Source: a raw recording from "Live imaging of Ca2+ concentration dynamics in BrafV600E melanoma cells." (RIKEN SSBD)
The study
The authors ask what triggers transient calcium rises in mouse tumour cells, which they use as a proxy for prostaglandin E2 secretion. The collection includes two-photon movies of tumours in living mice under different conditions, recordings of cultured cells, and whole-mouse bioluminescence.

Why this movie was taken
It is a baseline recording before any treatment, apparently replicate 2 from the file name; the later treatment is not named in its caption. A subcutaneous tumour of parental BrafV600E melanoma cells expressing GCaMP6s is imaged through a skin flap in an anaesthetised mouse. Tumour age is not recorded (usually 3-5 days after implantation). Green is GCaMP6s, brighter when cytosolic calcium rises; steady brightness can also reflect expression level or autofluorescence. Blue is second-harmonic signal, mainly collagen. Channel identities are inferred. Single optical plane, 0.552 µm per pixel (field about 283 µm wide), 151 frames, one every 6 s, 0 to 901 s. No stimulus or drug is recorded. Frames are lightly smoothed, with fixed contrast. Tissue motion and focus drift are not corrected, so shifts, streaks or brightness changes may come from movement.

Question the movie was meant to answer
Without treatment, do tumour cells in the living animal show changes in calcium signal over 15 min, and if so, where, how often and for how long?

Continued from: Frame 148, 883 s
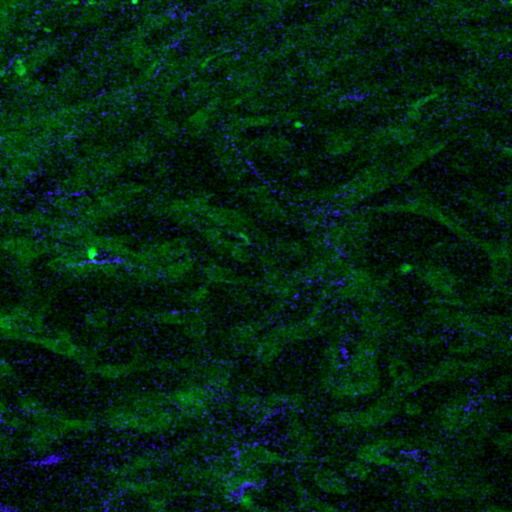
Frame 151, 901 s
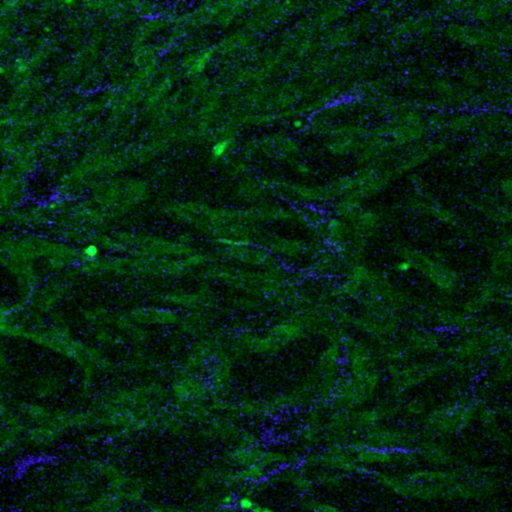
A small upper-central tumour cell may be starting its fourth calcium rise as the recording ends. Its GCaMP6s is not distinguishable at 889 s, but a compact body about 10 µm long is bright at 895 s and remains so at 901 s. It lies within about 7 µm of where a small cell fired near 114, 400 and 649 s, and the gap of about four minutes since the last of these is close to the earlier ones. Renewed ER release is therefore likely, although no outline was visible beforehand, fibres and cell profiles also rearrange by 901 s, and its decline goes unrecorded. Its neighbours stay dim.

Over 15 min, then, this untreated tumour shows about twenty probable rises from only about eleven cells, mostly lasting about a minute or less, with one cell staying raised for more than two minutes at a time. Seven of those cells probably fire more than once, at intervals of roughly four to six minutes. No wave was seen, and recurrence in the same cells favours local or cell-intrinsic triggers, probably acting through store release. Neither the trigger nor prostaglandin E2 secretion was measured, and motion makes the exact count uncertain.

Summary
Untreated BrafV600E melanoma cells mostly hold cytosolic calcium low, but a small set of cells repeatedly let it rise and then restore it. GCaMP6s shows about twenty probable rises from about eleven cells. Seven of these cells probably fire more than once, at intervals of roughly four to six minutes: the gap-edge cell near 42, 348 and 667 s; the small upper-central cell near 114, 402, 649 and probably 895 s; the left-edge cell from about 168, 440 and 727 s; and the elongated, right-hand, top and oval cells twice each. Onsets were irregular across the field, with none between about 520 and 595 s.

Most rises began within 6–20 s, held a plateau and spent about 30–60 s above half height; the left-edge cell stayed raised for more than two minutes at a time. Known calcium physiology suggests IP3-gated ER release, perhaps prolonged by store-operated entry, then removal by SERCA and plasma membrane pumps. None of these was tested. Dim cells usually separated the responders, so no travelling wave was evident. Tissue motion repeatedly sampled other depths, notably at 246–270 s and 607–619 s, leaving several events provisional.

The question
Yes: tumour cells in the living animal show calcium rises without treatment, so the movie answers this clearly. Most rises filled outlines already faintly visible while the surrounding cells and fibres kept their places. A second untreated tumour recorded the same way also shows many such rises.

"Where" is partly answered: responders are scattered, nine of eleven in the upper half of the field. "How long" is answered approximately: about a minute or less, with one cell much longer. "How often" is answered approximately: more than one rise per minute in this field, and one every four to six minutes in a cell that repeats. Uncorrected motion and a single plane prevent an exact count. Prostaglandin E2 secretion and the trigger were not measured. In cultured MDCK cells only about one calcium transient in ten is followed by detectable prostaglandin signalling in neighbours (PMC10945702), so these rises cannot be counted as secretion events.

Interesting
1. Firing recurs in the same cells. The gap-edge cell's two intervals are 306 and 319 s, and the small upper-central cell's are about 290, 250 and 250 s. Store refilling and receptor recovery could set such a rhythm, as could a recurring local stimulus. Confidence is high for repetition in the gap-edge, right-hand, elongated and oval cells, and moderate for the small cell's last two rises, when the plane had shifted. Longer, motion-corrected volumes and SERCA or IP3-receptor inhibition would test it.

2. Two distant pairs start nearly together twice: the gap-edge and right-hand cells, and the top and left-edge cells, over 100 µm apart. The gap-edge cell's first rise had no partner, and cells with similar intervals that coincide once will tend to do so again. Confidence in coupling is low; compare with shuffled event times, then block ATP receptors or gap junctions.

3. The left-edge cell keeps calcium raised for more than two minutes at a time and goes dark between phases even when the same tissue plane is in view, so this is not simply high expression. Sustained store-operated entry is a candidate. Confidence is moderate; blocking Orai channels would test it.

